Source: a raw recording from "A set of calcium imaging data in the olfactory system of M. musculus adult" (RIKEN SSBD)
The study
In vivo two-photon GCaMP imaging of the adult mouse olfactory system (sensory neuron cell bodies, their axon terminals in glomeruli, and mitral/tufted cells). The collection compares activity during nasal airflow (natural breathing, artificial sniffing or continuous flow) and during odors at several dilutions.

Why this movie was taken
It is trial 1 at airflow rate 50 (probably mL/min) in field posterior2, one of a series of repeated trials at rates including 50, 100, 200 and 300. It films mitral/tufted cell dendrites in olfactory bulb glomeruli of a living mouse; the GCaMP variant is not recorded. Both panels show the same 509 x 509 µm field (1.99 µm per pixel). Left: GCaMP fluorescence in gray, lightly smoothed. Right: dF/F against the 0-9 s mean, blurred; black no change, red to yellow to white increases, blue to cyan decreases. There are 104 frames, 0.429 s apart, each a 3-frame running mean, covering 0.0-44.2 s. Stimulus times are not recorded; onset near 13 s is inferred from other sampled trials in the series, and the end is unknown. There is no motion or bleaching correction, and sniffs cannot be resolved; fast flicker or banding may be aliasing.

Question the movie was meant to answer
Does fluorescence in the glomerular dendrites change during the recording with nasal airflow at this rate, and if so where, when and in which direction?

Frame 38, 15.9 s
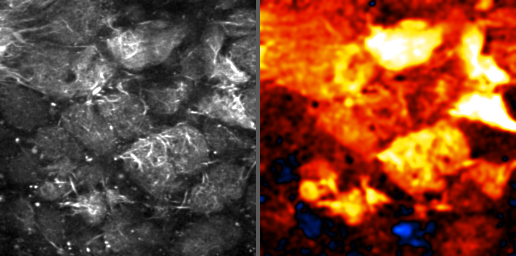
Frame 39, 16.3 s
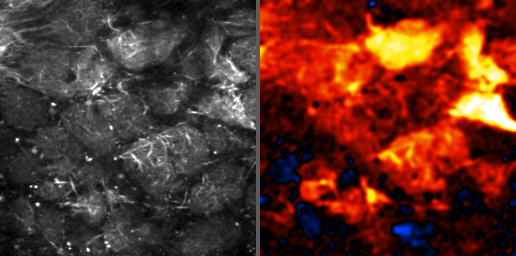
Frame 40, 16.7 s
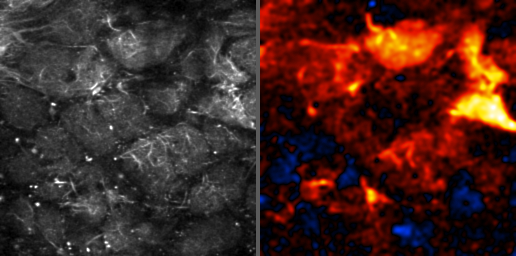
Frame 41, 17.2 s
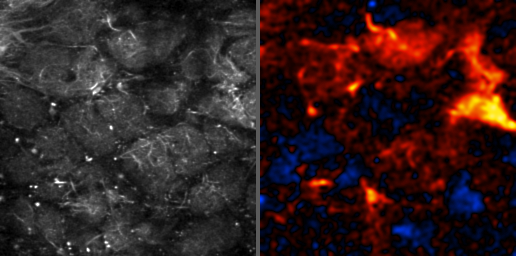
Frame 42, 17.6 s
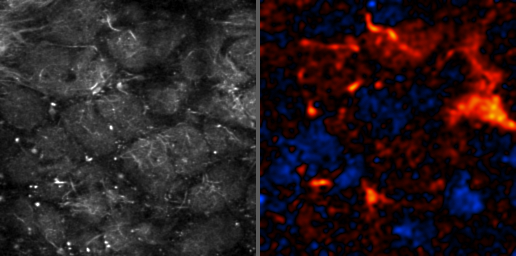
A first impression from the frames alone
One glomerulus responds in opposite phase and then in two steps. The frames show a slight dip while neighbours peak, a rise from about 17.6 s to a plateau near 40%, a second climb at 23.6-24.9 s to about 100%, then a slow fall over roughly ten seconds. The outline is sharp and the raw tuft brightens, so movement is unlikely. Earlier notes report the same course in three repeat trials and continued suppression at the highest rate until about 24 s. Offset responses are known in a few glomeruli with odors; such a response to air alone, preceded by a separate rise while air probably still flows, is not explained by the background. Release from inhibition followed by an offset response is inference.

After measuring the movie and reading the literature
One glomerulus fires when the airflow stops
In a mouse's smell centre, one small cluster of nerve-cell branches stays quiet or dims slightly when air blows through the nose while most neighbours light up. It then brightens strongly when the air apparently stops, and at the gentlest flow it also begins brightening early, giving two steps.

What cannot be tested comes first. Valve times are missing, airflow duration appears constant, and neither sensory-terminal imaging nor receptor block is available. Cause is therefore untested.

The observation is real. Most glomeruli in this field light up when air begins to flow at about 13.3 s. One near the lower-left corner does not. In the main movie it dips weakly, climbs from about 17 s to a plateau, jumps again to a peak at 24.9 s, and decays over about ten seconds. The display's dF/F gives roughly -4%, +42% and +106%. Lateral drift, saturation, spillover and the three-frame running mean do not explain this course.

Dip and late step occur in six of six movies; three rate-50 trials correlate at 0.988 or better. The early step is clear in three of three movies at 50, small in the one at 100, and absent in two of two at 200 and 300. Its inverse relation to field activity is suggestive only (p 0.07, six movies), and recording order is unknown.

The higher rates date the stimulus end. Eleven sustained ROIs at 200 and 300 collapse with half-falls of 23.5-24.2 s, and the target follows by about 0.3-0.7 s. Airflow thus very probably stops near 23 s, making the late step an OFF response.

Release from bulb inhibition is weaker than first proposed. Early escape as neighbours quieten fits it, and stronger excitation drives more suppression in some mitral/tufted glomeruli (PMC11908152). But at rate 50 none of 26 ROIs fell consistently at offset. A second suppressed glomerulus, g23, barely overshot, and three glomeruli excited at onset also showed OFF rises. The late step did not grow steadily with deeper suppression either. So suppression is neither sufficient nor necessary for OFF activity here. Intrinsic rebound, unseen glomeruli or a nasal OFF signal remain; suppression is usually mirrored in glutamate input (PMC8059884), which keeps the nose a serious rival.

The response is the strongest but not unique: four of 26 ROIs rise at offset in all six movies, though only the target exceeds +50%.

The nearest known work is PMC13066794, where post-odor patterns in mitral/tufted glomeruli invert odor-evoked ones; PMC3578271 found odor OFF responses in 2% of responding glomerular regions. What is left as new is an OFF response to airflow alone with a flow-dependent early step. The probable source paper, Iwata et al. 2017, could not be read and may show it. I rate this a reproducible new case of a known kind, from one field of one mouse.

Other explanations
1. Nasal origin (sensory neurons reduced by flow, or driven by return of a nasal gas, temperature or humidity). For: MT suppression is usually mirrored in glutamate input (PMC8059884); suppression neither predicts nor is required for OFF across ROIs. Against: simple washout and return should not overshoot the pre-flow level, and at 50 the rise begins during flow. No terminal imaging. About 0.4.
2. Other bulb mechanisms not needing release from the imaged neighbours (intrinsic rebound, adaptation, unseen glomeruli). Cannot be separated here; included within the bulb share.
3. Fixed-delay slow ON response to airflow or a contaminant. Against: coincides with the collapse of 11 sustained ROIs at 200-300, and the early step shrinks with flow. For: the delay from onset was constant in every movie. About 0.07.
4. Animal movement or sniffing at valve closure. Anaesthesia state is unknown, and sniff bursts at offset can mimic OFF responses (PMC3610170). Against: near-identical traces (r 0.988-0.994) and few glomeruli. About 0.05.
5. Lateral motion, saturation, spillover, running mean or display scaling: below 0.02.
6. Rate effect confounded by recording order or habituation: untestable, about 0.2, for the graded part only.

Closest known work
- PMC13066794 (opened), nearest. Two-photon imaging of mitral/tufted glomeruli in Thy1-GCaMP6f mice: ON and OFF patterns after odors are anticorrelated and persist for seconds; the text mentions rebound excitation after suppression. Same: low during, active after, slow decay; tile ON and OFF are anticorrelated here (Spearman -0.39 to -0.89; at 200-300 largely because ON responses end). Differs: odors, awake mice; no flow-rate series or two-step course in the passages read. Left as new: the same kind of OFF response to airflow alone, with a flow-dependent early step.
- PMC3578271 (opened). OFF responses in 3% of juxtaglomerular cells and 2% of responding glomerular regions, with varied odor duration. Differs: odor.
- PMC11908152 (opened, a check, preprint). Stronger excitation drives more suppression in subsets of MT glomeruli. Differs: odor concentration.
- PMC8059884 (opened). MT suppression nearly always accompanied by glutamate suppression. Supports the nasal rival.
- PMC13116878 (opened). Basal and airflow-driven activity differs among glomeruli. No OFF response in the passages read.
- PMC3027679 (opened). Flow-rate effects in rat, including deodorized air. No offset rebound in the passages read.
- PMC6397952 (opened). M/T cells signalling odor decrements at matched airflow.

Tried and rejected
- Lateral motion, saturation, contamination: rejected.
- Different dendrites for the two steps: not supported at rate 50 (map correlation 0.49-0.67).
- Late step as release from imaged neighbours: failed at 50.
- Suppression as the predictor of OFF size: failed. g23 is suppressed with little overshoot; g6, g10 and g19 are excited at onset with OFF rises.
- 'Only one glomerulus': narrowed. Four of 26 ROIs have OFF rises in all six movies, and seven of 26 in all three rate-50 trials. g22 (lower middle) resembles the target weakly: +26, +17, +19% at 50, then +3, -3, -13%, with an OFF step of 0.08-0.48. It just misses the OFF criterion in 50_2, and its early level is not a clear rise by the stricter test.
- Tile-level OFF maps have background: 84-189 tiles above +15% at offset, but 1-36 in control windows.
- Necklace/CO2 explanation: search gave nothing on airflow OFF; identity unknown.
- Duration test: impossible; duration appears constant.

